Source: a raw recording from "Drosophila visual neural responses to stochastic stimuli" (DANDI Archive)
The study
The authors altered ion channel expression in single cell types of the fruit fly's motion-detection circuit, and asked how the timing of excitatory and inhibitory inputs sets the speed tuning of the direction-selective cells T4 and T5. Mi1 is an excitatory medulla input to T4.

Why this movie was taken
It is one of many recordings of Mi1 responses to visual stimuli, from control flies and from flies with a manipulated channel, made to compare response dynamics. This living female overexpresses the potassium channel slowpoke in Mi1. One panel shows two-photon fluorescence (930 nm excitation) of GCaMP6f in Mi1 in the optic lobe; brighter means higher calcium. What was shown to the fly during this clip is not stored. Horizontal stripes or uniform flicker are probably stray stimulus light. The clip runs 0 to 59.69 s, 195 frames, 4 raw frames averaged each (about 0.31 s per frame), from late in the recording. Times assume 13 Hz; a header says 3 Hz, taken as an error. Averaging hides faster changes. Frames appear already motion-corrected, so black margins and jumps may remain. Contrast is fixed; scale and orientation are unknown. The excerpt was not chosen for its content and may be uneventful.

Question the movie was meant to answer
Does Mi1 calcium fluorescence change over time in this fly, and if so where, when and how fast?

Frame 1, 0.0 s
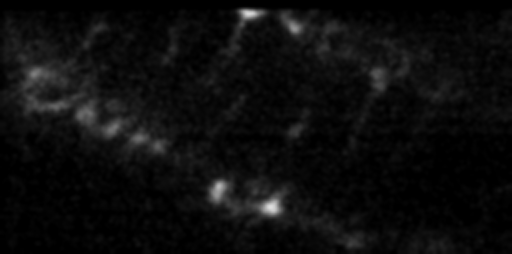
Mi1 is a columnar neuron of the fly medulla, with about one cell per column, so a row of Mi1 arbors samples neighbouring points in visual space. From other work, L1 inhibits Mi1: driving L1 hyperpolarizes Mi1 and lowers its calcium in layers 8–10 [PMC6079023]. A glutamate-gated chloride channel carries much of this, but Mi1 keeps its ON response when it alone loses that channel, and GABA receptors contribute, so the sign inversion is spread over several synapses [PMC6845231]. When light increases, Mi1 depolarizes, calcium enters, and its terminals, thought to be cholinergic [PMC5435463], excite T4 dendrites in layer M10. Mi1 arborizes mainly in M1, M5 and M9/10. Slowpoke is a calcium-activated potassium channel, so extra copies might repolarize Mi1 sooner and shorten its responses, shifting the excitatory timing that T4 receives. This clip alone, without a control or a stimulus record, cannot test that.

At the start, the Mi1 arbors form a slanting row of separate varicosities, with a second, sparser row across from it and thin neurites running between them. These rows are probably two medulla layers joined by the axons of single columns, though I cannot say which is M10. GCaMP6f signal is uneven: two neighbouring swellings in one row and one in the opposite row are much brighter than the rest. That could mean higher calcium, more indicator, or better focus, and only change over time can separate these.

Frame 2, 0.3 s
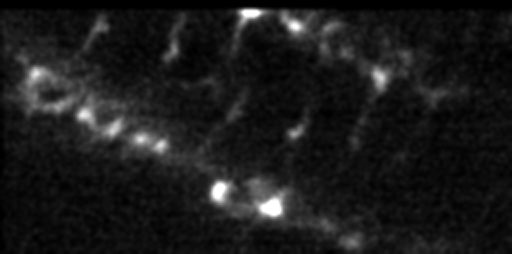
GCaMP6f signal rises in nearly every Mi1 arbor at once, about doubling within 0.3 s. Varicosities brighten in both rows, and the neurites between them, barely visible before, now stand out along more of their length. If this is calcium, Mi1 cells in many columns depolarized together and calcium rose along their axons as well as in their swellings. A light increase across the visual field could do this by relieving L1's inhibition in every column at once. GCaMP6f is fast enough for such a step, but averaging hides its true onset.

So uniform a rise needs caution. The non-cell background also lifts slightly, and a small change of focal plane could brighten many arbors together; the clip starts partway through a longer recording, so what came just before is unknown. Stripes of stray stimulus light are not yet evident, so that light does not explain the rise. The swellings that were already brightest are now saturated, so their rise cannot be compared with their neighbours'. A later fall in the arbors while the background holds steady would favour calcium.

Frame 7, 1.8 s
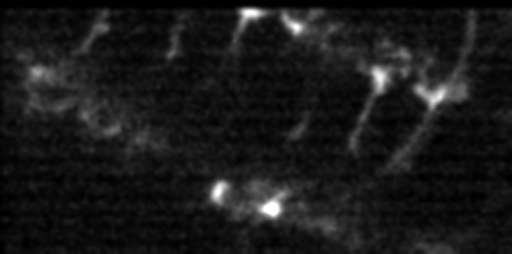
Mi1 columns now diverge: one cell's calcium signal climbs while many others fall. In the column at the far end of the upper row, the forked arbor and its axon are faint at 0.6 s, clear by 0.9 s, at a plateau by 1.2 s and still bright at 1.8 s. The neighbouring axon also strengthens. Across from them, the chain of varicosities dims gradually, then more steeply after about 1.2 s, until its last swellings nearly vanish. Faint stripes, probably stray stimulus light, appear from about 0.6 s, so the stimulus may have changed just as the columns parted.

Opposite changes at the same time rule out a simple change in detector gain or stray light. Each Mi1 views its own point in space, so local brightening could release one column from L1 inhibition while darkening restores it in others. The slow fall would then combine calcium clearance and indicator decay, not slowpoke kinetics alone.

A small focal shift is a serious alternative, because an entire axon appears as other neurites fade. The two brightest swellings hold their place and only begin to dim, so any shift is probably in depth or tilt. Return of the same varicosities with unchanged shapes would favour calcium.

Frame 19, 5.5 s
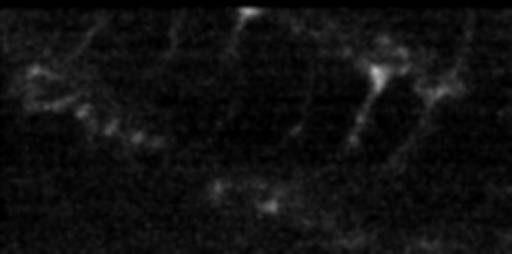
Mi1 calcium rises and falls repeatedly across many columns, and the balance between columns shifts as it does. Nearly every arbor dims by 2.5 s, recovers by 3.1 s, brightens again at 4.3 s and is faint by 5.5 s. Such shared swings could come from light changes reaching many columns through L1, but small depth movements could also produce them.

The column-specific changes are harder to explain by one common factor. The two forked cells at the far end of the upper row recover together by 3.1 s; then the inner one strengthens to its peak at 4.3 s and is still clear at 5.5 s, when its outer neighbour has nearly faded. The two brightest lower-row swellings drop after 1.8 s and are still far below that level at 5.5 s, so their earlier brightness was not simply high indicator content. Stripes, probably stray stimulus light, persist until about 5.2 s and are nearly gone by 5.5 s. For most of that time the forked cells are high and the lower row is low, so the two groups may be responding differently to one stimulus.

The chain of varicosities returns in the same places, which favours calcium over a lasting focal shift. Without the stimulus record, these falls cannot be attributed to slowpoke.

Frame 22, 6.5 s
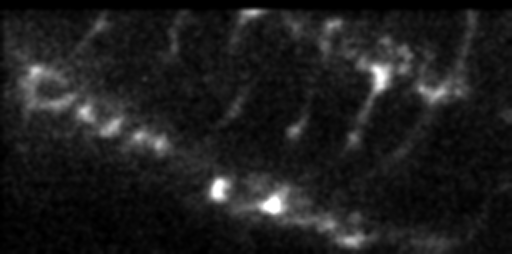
Mi1 calcium climbs again across most columns, but the two layers do not start together. The pair of large lower-row swellings brightens first, by 5.8 s, with the chain of varicosities beginning to stir, while the inner forked cell in the upper row and its axon still dim slightly. By 6.2 s the chain is rising clearly and both forks have started, and by 6.5 s the forked arbors and several axons are bright. Voltage spreads along an axon within milliseconds, so a lag of about 0.3 s is unlikely to be conduction; columns receiving light at different moments, or calcium handled differently in different compartments, are likelier. The lower row begins to recover just after the stripes of probable stimulus light have gone, so a change of stimulus is a plausible trigger.

The rise takes about 1 s, slower than GCaMP6f itself requires, suggesting sustained or repeated excitation, probably through reduced L1 inhibition. The swellings return in place with similar outlines and saturate again, favouring calcium, although the arbor at the upper edge dims between 6.2 and 6.5 s, so some depth movement remains possible.

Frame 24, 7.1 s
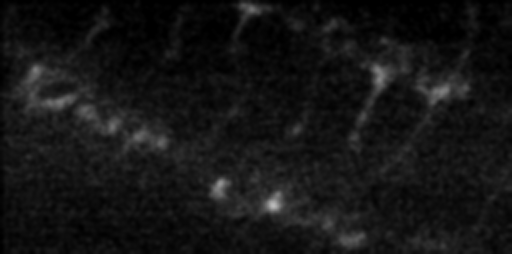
Mi1 calcium probably falls across most columns, ending the rise of the previous second, but the tissue also moves. The chain of varicosities and upper-row arbors dim by 6.8 s and more by 7.1 s. Of the two large lower-row swellings, one leaves saturation by 6.8 s and the other only by 7.1 s; saturation hides when each began to fall. A decline within 0.6 s is compatible with GCaMP6f decay after Mi1 repolarizes, perhaps as L1 glutamate release resumes, with slowpoke possibly assisting.

Not everything fades alike. The outer forked cell's axon sharpens into a thin, continuous line and keeps most of its signal, and the stem of the arbor at the upper edge stays distinct, while the ring-shaped arbor at the end of the chain flattens. The black margin also disappears, showing that the motion correction changed. A different plane through the arbors would explain these shape changes, so this fall is weaker evidence for calcium than the earlier ones, and its speed should not be read as slowpoke kinetics.

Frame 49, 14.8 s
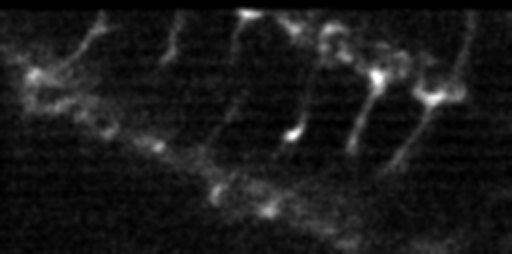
Mi1 cells take turns: different groups reach high calcium at different times, as expected if local light releases each column from L1 inhibition separately. The large lower-row pair saturates at 8.0 s and again from 8.9 to 9.5 s, then falls to about half by 10.2 s. The inner forked cell joins the first of these peaks but stays dim through most of the second and sinks to a low level by 10.2 s. By 11.1 s the ring-shaped arbor and the neurites at the upper edge have strengthened, and the upper-edge arbor peaks at 11.7 s while most of the rest is weak.

Stripes of probable stimulus light return near 11 s, having been absent since 5.5 s. The outer forked cell and its axon, dim until then, begin to recover at 12.6 s and are bright by 13.5 s; the inner one flares only at 14.5–14.8 s, along with a swelling on a neighbouring axon between the layers, possibly an M5 arbor. The lower pair stays low. So the outer cell has again been high, and the lower pair low, while stripes were present.

This order is not a smooth sweep along the row, so it suggests patchy input rather than one moving edge. Movement remains a rival: the margin changes, and by 14.8 s the lower pair looks thinner and its surroundings more diffuse, so a tilt favouring the upper layer could exaggerate the final contrast.

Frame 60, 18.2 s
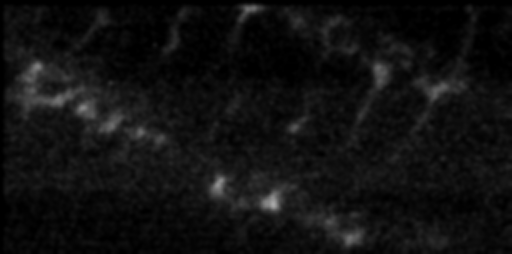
Mi1 calcium falls from a peak in the upper layer, but columns leave it on different schedules. The possible M5 swelling dims by 15.4 s while both forked cells reach or stay near saturation. Stripes of probable stimulus light end at about that time. All of these dim by 15.7 s; then at 16.0 s the lower layer rebounds, with the chain, the ring and the large lower-row pair all brightening within 0.3 s, a faster return there than in the forks. A similar recovery of the lower row followed the end of the previous stripes, near 6 s.

The outer fork and its axon fade through 16.6 s. At 16.9 s both forks and the lower pair rebound together, each by roughly half, while the M5 swelling hardly changes. By 17.5 s the inner fork is falling as the outer one recovers a little. Column-by-column release from L1 inhibition on top of a shared drive would explain this.

By 18.2 s the upper arbors and axons are faint, yet the lower pair and chain remain clear. Calcium may clear more slowly there, but the lower swellings sharpened and the ring reopened around 16.0 s. That supports the earlier suspicion of tilt, so the contrast between layers is weak evidence. The decline over 1–2 s probably includes dwindling input, and cannot measure slowpoke's repolarization.

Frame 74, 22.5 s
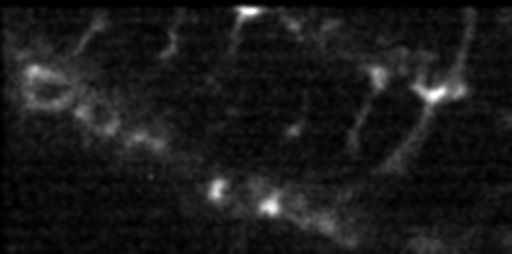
The outer forked Mi1 cell goes from near silence to its strongest calcium signal of this interval, partly out of step with its neighbours. It almost vanishes by 20.3 s, just as the inner fork, the arbor at the upper edge and the large lower pair brighten. Stripes of probable stimulus light return at 20.9 s, about ten seconds after they last appeared, and in the same frame the outer cell recovers while those others dim, which fits columns released from L1 inhibition at different moments. A lull in nearly every arbor follows at 21.2–21.5 s. By 22.5 s both forks, the upper-edge arbor and the lower pair have risen together within about 0.7 s, suggesting an input shared by many columns. The outer cell's calcium rises together in the neurite beyond its fork, the fork and the axon, so much of the cell probably depolarized.

Stripes are evident at 21.8 s while most arbors are dim, so this light cannot by itself produce the signal; it may still mark a stimulus to which the outer cell responds after a delay. Depth movement may contribute: the last lower-row swelling fades by 21.8 s and recovers only a little, and the outer axon broadens and changes course.

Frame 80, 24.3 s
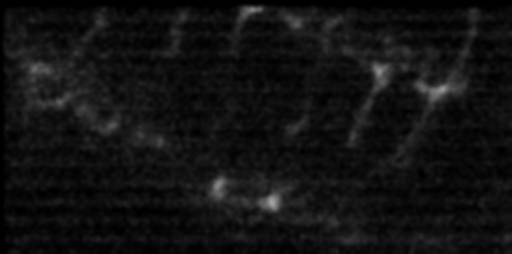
Mi1 calcium reaches a shared peak and then probably falls across both layers, while the inner forked cell gains on its outer neighbour. Both cells dip at 23.1 s and rebound by 23.4 s along with the rest of the row, but only the inner one climbs well above its 22.5 s level, saturating by 23.7 s as its axon brightens. That difference again suggests unequal column inputs on top of a common drive. The one-frame dip is too uniform and too brief to distinguish a pause in excitation from movement or a change in signal collection.

From 23.7 to 24.3 s, the forks, chain and large lower pair all fade. Returning L1 inhibition could let Mi1 repolarize and calcium clear at about this speed. The stripes become clearer meanwhile, so a general loss of detector gain is unlikely. Movement still contributes: the outer axon looks thinner, the possible M5 swelling stretches along its neurite, and the ring opens. The decay therefore cannot isolate slowpoke's effect.

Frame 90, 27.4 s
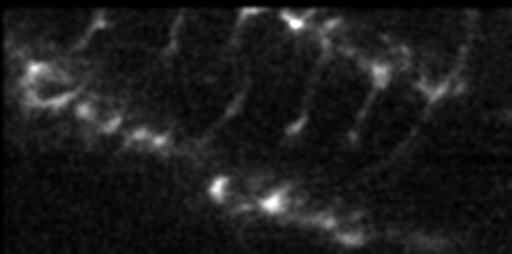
Mi1 calcium alternates between groups of columns, then rises broadly. The large lower-row pair brightens by 24.9 s but loses much of its signal by 25.2 s, just as the outer fork, its axon and the possible M5 swelling strengthen. The outer fork stays high at 25.8 s while the inner one is faint. An arbor beside the upper-edge one also switches on and holds its signal from 25.5 s onward, one of the few sustained responses so far. Stripes of probable stimulus light fade from about 25.5 s, and by 26.5 s the pattern has reversed: the lower pair is near saturation and the outer fork is fading. The lower pair has now recovered about a second after each of three disappearances of the stripes, which suggests a stimulus change rather than chance. Tilt could exaggerate the exchange, since the outer axon is broad at 25.2 s and thin by 27.4 s.

At 27.4 s the ring, the chain, the arbor beside the upper edge, the inner fork and a neurite between the layers all rise together, while the outer fork stays weaker. A shared input, probably less L1 inhibition, adds to the local ones. The stripes are absent by then, so stray light does not explain this rise. The last lower-row swelling is clear again by 26.5 s, so its earlier loss was reversible. The lower pair's drop within 0.3 s is compatible with GCaMP6f decay, but cannot isolate slowpoke.

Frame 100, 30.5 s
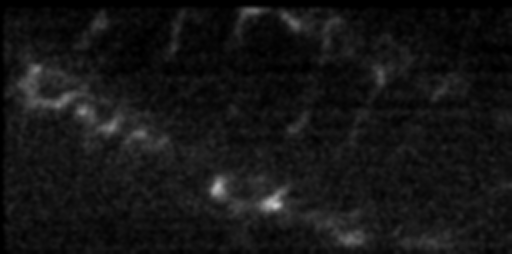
One Mi1 axon carries a brief calcium transient within a broader rise and fall. Most arbors lose signal by 28.0 s, while the outer fork, after a dip, regains its level. By 28.6 s the chain, the lower pair, the upper-edge arbors and the possible M5 swelling rebound, and the outer fork fades to a low level by 28.9 s. Over the same two frames an axon brightens along its length, from a swelling between the layers to the end of the chain. It rises and falls with the chain, supporting the idea that these neurites link the two layers. Its swelling may be another M5 arbor. By 29.5 s it has almost vanished and the chain is weaker, yet the outer fork is back and the lower pair is still near saturation through 29.8 s.

Brief, local release from L1 inhibition could produce this alternation. However, the outer axon is broad at 28.0 s and thin at 29.8 s, and the motion-correction margin changes too, so its antiphase may be partly focal. By 30.5 s nearly all arbors dim, the outer fork most; the 0.6 s loss of the linking axon is compatible with GCaMP6f decay but cannot reveal slowpoke's contribution.

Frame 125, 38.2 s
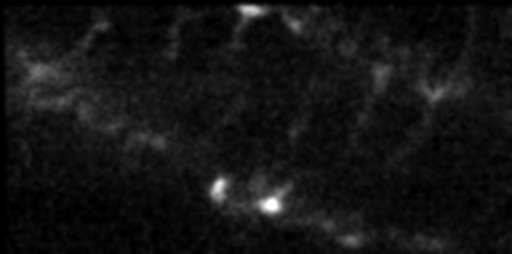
Mi1 columns go through two broad calcium peaks, with the outer forked cell out of step in between. Stripes of probable stimulus light return at about 30.8 s, again some ten seconds after the previous bout, and last until about 35.5 s. The inner fork and the upper-edge arbor are strong at 31.7 s, the outer fork less so, and most of the row has dimmed by 32.9 s. The outer cell then brightens along its axon and the neurite beyond the fork, peaking at 33.8 s and holding to 34.5 s; the upper-edge arbor saturates beside it at 34.2 s, but the inner fork and the lower layer stay weak. Once the stripes have gone, the inner fork, its axon and the lower pair surge together to saturation at 36.6 s. Patchy release from L1 inhibition on top of a shared drive fits this. As in earlier bouts, the outer cell is high during the stripes and the lower pair is high after them, so the stripes probably mark a stimulus that these groups answer with opposite timing.

By 38.2 s both forks have collapsed, but the lower pair and the upper-edge arbor remain bright. Since these sites lie in opposite layers, a tilt favouring one layer cannot explain the contrast. Local defocus still may: the inner fork and chain look blurred, so the inner fork's loss within about 1.6 s cannot measure slowpoke's repolarization.

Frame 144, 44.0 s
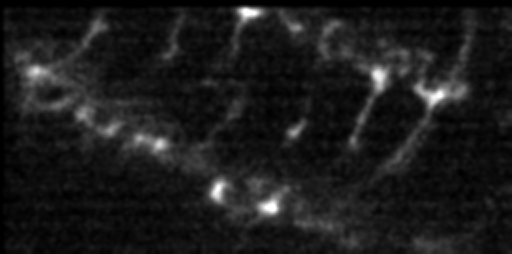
Mi1 calcium sinks to a quiet phase across both layers, then surges in nearly every column. The chain and ring first rebound at 38.8 s while the outer fork falls silent; the lower pair leaves saturation by 39.4 s, and most arbors are faint at 41.2 s. Stripes of probable stimulus light begin to return about then. A small shared rise follows at 41.8 s: both forks nearly double, while the chain, the lower pair and the upper-edge arbor gain less and have fallen back by 42.2 s, when the forks and the outer cell's neurite are still clear. The forks fade by 43.1 s as the lower pair edges up. By 44.0 s the forks, ring, chain, possible M5 swelling and linking axon have all risen together, within 0.9 s.

A broad light increase relieving L1 inhibition in many columns would fit, after a smaller one at 41.8 s. The outer cell's strong response comes about 2–3 s after the stripes return, as in some earlier bouts, but here the lower pair joins it, so the two groups are not always opposed. The last lower-row swelling stays faint, arguing against a simple gain change. A depth shift may add to the sharpness at 44.0 s; the chain regained both distinct swellings and brightness at 38.8 s, so its blur at 38.2 s could have been low calcium as well as defocus.

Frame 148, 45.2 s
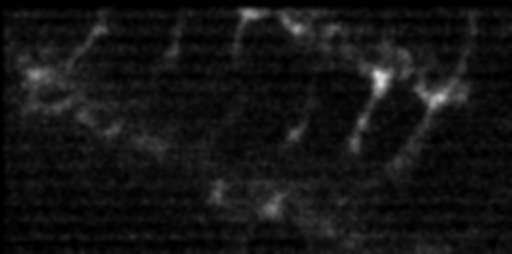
Mi1 calcium falls from the shared peak in most columns, while the inner forked cell climbs further. The chain starts to dim by 44.3 s, as the outer fork, its axon and the neurite beyond it still gain. The large lower pair stays near saturation until 44.6 s, then drops to a faint trace within about 0.6 s, and the linking axon disappears alongside it. The inner fork rises by about a third, saturating at 44.6 s as its axon strengthens, and at 45.2 s is still near its 44.0 s level, while the outer fork has lost a third. The inner column probably still receives drive while L1 inhibition returns to others.

A tilt favouring the upper layer cannot explain everything, because the saturated upper-edge arbor also fades by 44.9 s, although it partly recovers by 45.2 s. Some local defocus is likely, since the chain's swellings blur into haze. The lower pair's fast fall is compatible with GCaMP6f decay after repolarization, but saturation hides its start and slowpoke's share cannot be separated. Stripes are plain at 45.2 s as most arbors dim, so signal collection has not simply failed.

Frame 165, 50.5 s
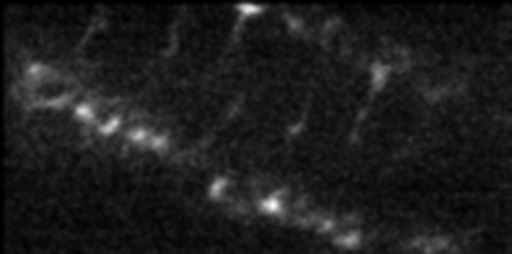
Mi1 calcium recovers in both layers at once, then the layers part as the forked columns fall silent. Nearly everything is weak at 45.8 s, the forks having lost about half their signal and the lower pair being almost dark. At 46.2 s the pair jumps to saturation, the chain's swellings reappear, and both forks and the upper-edge arbor brighten, all within one 0.3 s step. The inner fork goes on rising to 46.8 s. A second dip at 47.4–47.7 s is followed by another shared rebound at 48.0 s. The forks then drop by about half by 48.6 s and are near silent by 48.9 s, whereas the lower pair declines more gradually to 49.5 s. Returning L1 inhibition in the forked columns, with drive persisting in others, would fit this.

By 50.5 s the chain, last lower-row swelling and upper-edge arbor surge, the linking axon faintly returns, and the inner fork partly recovers. The outer fork stays a diffuse trace. Bright sites in both layers argue against a simple tilt, though local defocus may deepen the outer cell's loss. Stripes ended near 45.5 s, so stray light does not explain these rises; as after earlier bouts, the lower pair revived within a second of their end. The forks' collapse within about 0.9 s is compatible with GCaMP6f decay, but cannot isolate slowpoke.

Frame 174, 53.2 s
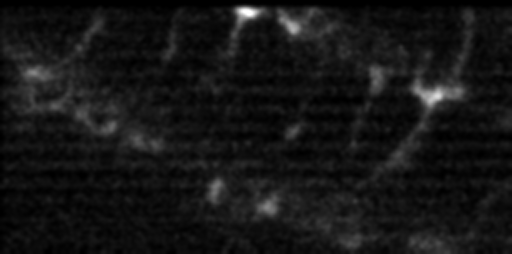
Mi1 calcium peaks in the lower layer and then shifts to columns of the upper layer, including the outer forked one. At 50.8 s the large lower pair saturates and the chain reaches its strongest signal so far; by 51.1 s the linking axon is at its brightest, from its swelling to the end of the chain, while the outer fork is still faint. Stripes of probable stimulus light return at about 51 s, and the outer fork, its axon and the neurite beyond it emerge at 51.4 s. Most arbors in both layers then dim together at 51.7 s, as if a shared drive lapsed. The linking axon is nearly gone by 52.3 s and the chain stays weak, but the upper-edge arbor saturates at 52.0–52.6 s, its neighbour rises with it, and the outer cell reaches high calcium at 52.6 s and again at 53.2 s. L1 inhibition returning to some columns while others are released would fit. This is the sixth bout of stripes and, as before, the outer cell brightens during it as the lower pair declines.

A tilt toward the upper layer may exaggerate this, since the margin shifts and the chain blurs. It cannot explain the inner fork, in that same layer, remaining weak. Stripes cover the whole field while the lower pair is fading, so stray light alone does not produce the outer cell's rise. The linking axon's loss within about 1.2 s does not isolate slowpoke.

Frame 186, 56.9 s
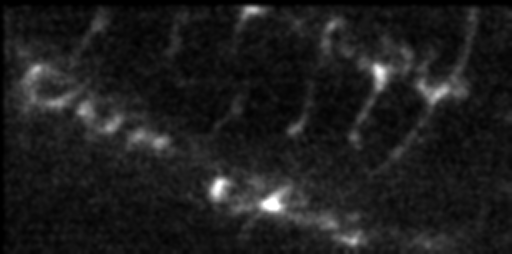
Mi1 calcium falls to a quiet phase in both layers, then recovers column by column. The upper-edge arbor holds near its peak to 53.5 s and remains visible, but most arbors are faint by 54.5 s, including the outer fork and its axon. By 55.1 s the large lower pair nears saturation and both forks return, while the chain, in the same layer as the pair, stays dim. The outer fork saturates briefly at 55.4 s, its strongest signal for about ten seconds. The inner fork and its axon strengthen by 55.7 s and hold as the outer fork drops to half by 56.3 s. The ring, chain and last lower-row swelling climb gradually and are clear by 56.9 s. This lag within one layer fits columns released from L1 inhibition at different moments.

Focus probably contributes to the late gain, because the ring opens and the outer axon thins. Stripes are plain through the trough and gone by 55.7 s, so the lower row has again been dim during a bout and bright after it, although this time the pair began to rise shortly before the stripes ended. If the stripes mark a patterned or flickering stimulus, these columns may see less light on average during it; their brightness cannot be read directly from the stripes. Slowpoke's share remains unresolved.

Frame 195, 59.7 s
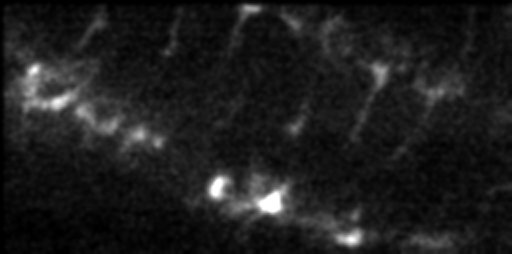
Mi1 calcium peaks in nearly every column at 57.8–58.2 s, then leaves the forked cells well before the lower layer. The ring, chain, lower pair and linking axon strengthen over about 0.9–1.2 s, and the ring, the pair and the last lower-row swelling exceed every earlier level in the clip. The forks take part differently: the outer one drops at 57.5 s, rebounds at 57.8 s with its axon, and neither passes its earlier best. The inner fork fades by 58.5 s, and both are faint by 59.1 s. The lower pair stays saturated and the ring dims only modestly, so drive probably persists in those columns while L1 inhibition returns to the forked ones. By 59.4 s the inner fork, upper-edge arbor and ring partly recover and the last lower-row swelling reaches its maximum, but the linking axon stays weak.

A tilt toward the lower layer could deepen the forks' loss, though the chain dips in that layer too. Stripes are absent, and the lower row is again at its brightest without them. Overall, Mi1 fluorescence changes in both layers over about 0.3 to 2 s, with shared swings, column-specific differences, and a slower ten-second alternation in step with the stripes. Most of this is probably calcium, with some movement; slowpoke's effect needs controls and the stimulus record.

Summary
Mi1 cells relay light increases to T4. From other work, L1 inhibits Mi1, partly through a glutamate-gated chloride channel, and brightening relieves this so that calcium enters. Here GCaMP6f reports calcium in two rows of Mi1 arbors, probably two medulla layers, and in the axons between them. Calcium repeatedly rose and fell. Nearly all arbors brightened by 0.3 s, broad peaks recurred near 6.5, 22.5–23.7, 31.7, 44.0 and 57.8 s, and most were quiet near 5.5, 21.3, 32.9 and 41.2 s. Columns also diverged: the outer forked cell peaked at 33.8 s while the inner one was weak, and the inner one stayed bright at 45.2 s as the large lower pair faded. Beneath this runs a ten-second rhythm. Stripes, probably stray stimulus light, appeared in six bouts of about 5 s; the outer forked cell was brighter during every bout (allowing a delay of about 1 s), and the lower pair was brighter after every one. Shared plus local release from L1 inhibition would fit, but what was shown is unknown. Shifts in depth or tilt account for some changes, and slowpoke's contribution cannot be separated.

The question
Yes for whether, where and when; speed is less certain. Mi1 fluorescence changes in varicosities of both layers, the forked arbors and the axons. Rises and falls take about 0.3–2 s and recur throughout, with no lasting decline; the ring and lower pair were brightest in the last 2 s. A slower component repeats every 10.0 s with the stripes, with the outer fork following them by about 1.8 s and the lower row high between bouts. The outer fork is scarcely visible at 0.0 s but clear at 24.3 s, and the lower pair and chain are weak at 45.2 s but strong at 59.7 s. Opposite changes between columns rule out gain alone, and reversible changes at fixed sites favour calcium. Averaging, saturation and focus distort the speed, and if 3 Hz were correct every duration would be about four times longer, though an exact 10 s cycle makes 13 Hz more plausible. Slowpoke's effect is not answered.

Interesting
1. Neighbouring forked cells are sometimes out of step (25.8, 33.8, 36.6 s). Their columns may receive different contrast. I am moderately confident they differ, less so about the cause. Volumetric imaging with a second, calcium-insensitive fluorophore and receptive-field mapping would test this.

2. Calcium signal appears along whole axons, including a linking axon that brightened near 51.1 s, together with the chain it reaches, and was nearly gone by 52.3 s. Depolarization may open calcium channels outside the terminals. I am fairly confident of the signal, but its source is a guess. Fast voltage and calcium imaging of single cells, with channel knockdown, could locate entry.

3. Two groups of arbors follow the same ten-second stripe cycle with nearly opposite timing: the outer fork is high during stripes, the lower row after them. In one control fly and another slowpoke fly, most arbors were likewise brighter between bouts, so the rhythm itself does not need extra slowpoke; a second control showed no such cycle. The outer columns may view a different screen region, or stimulus-locked movement may contribute, since the image also shifts slightly with the stripes. I am fairly confident of the rhythm, not of its cause. Recording with a logged stimulus, and mapping receptive fields, would test it.

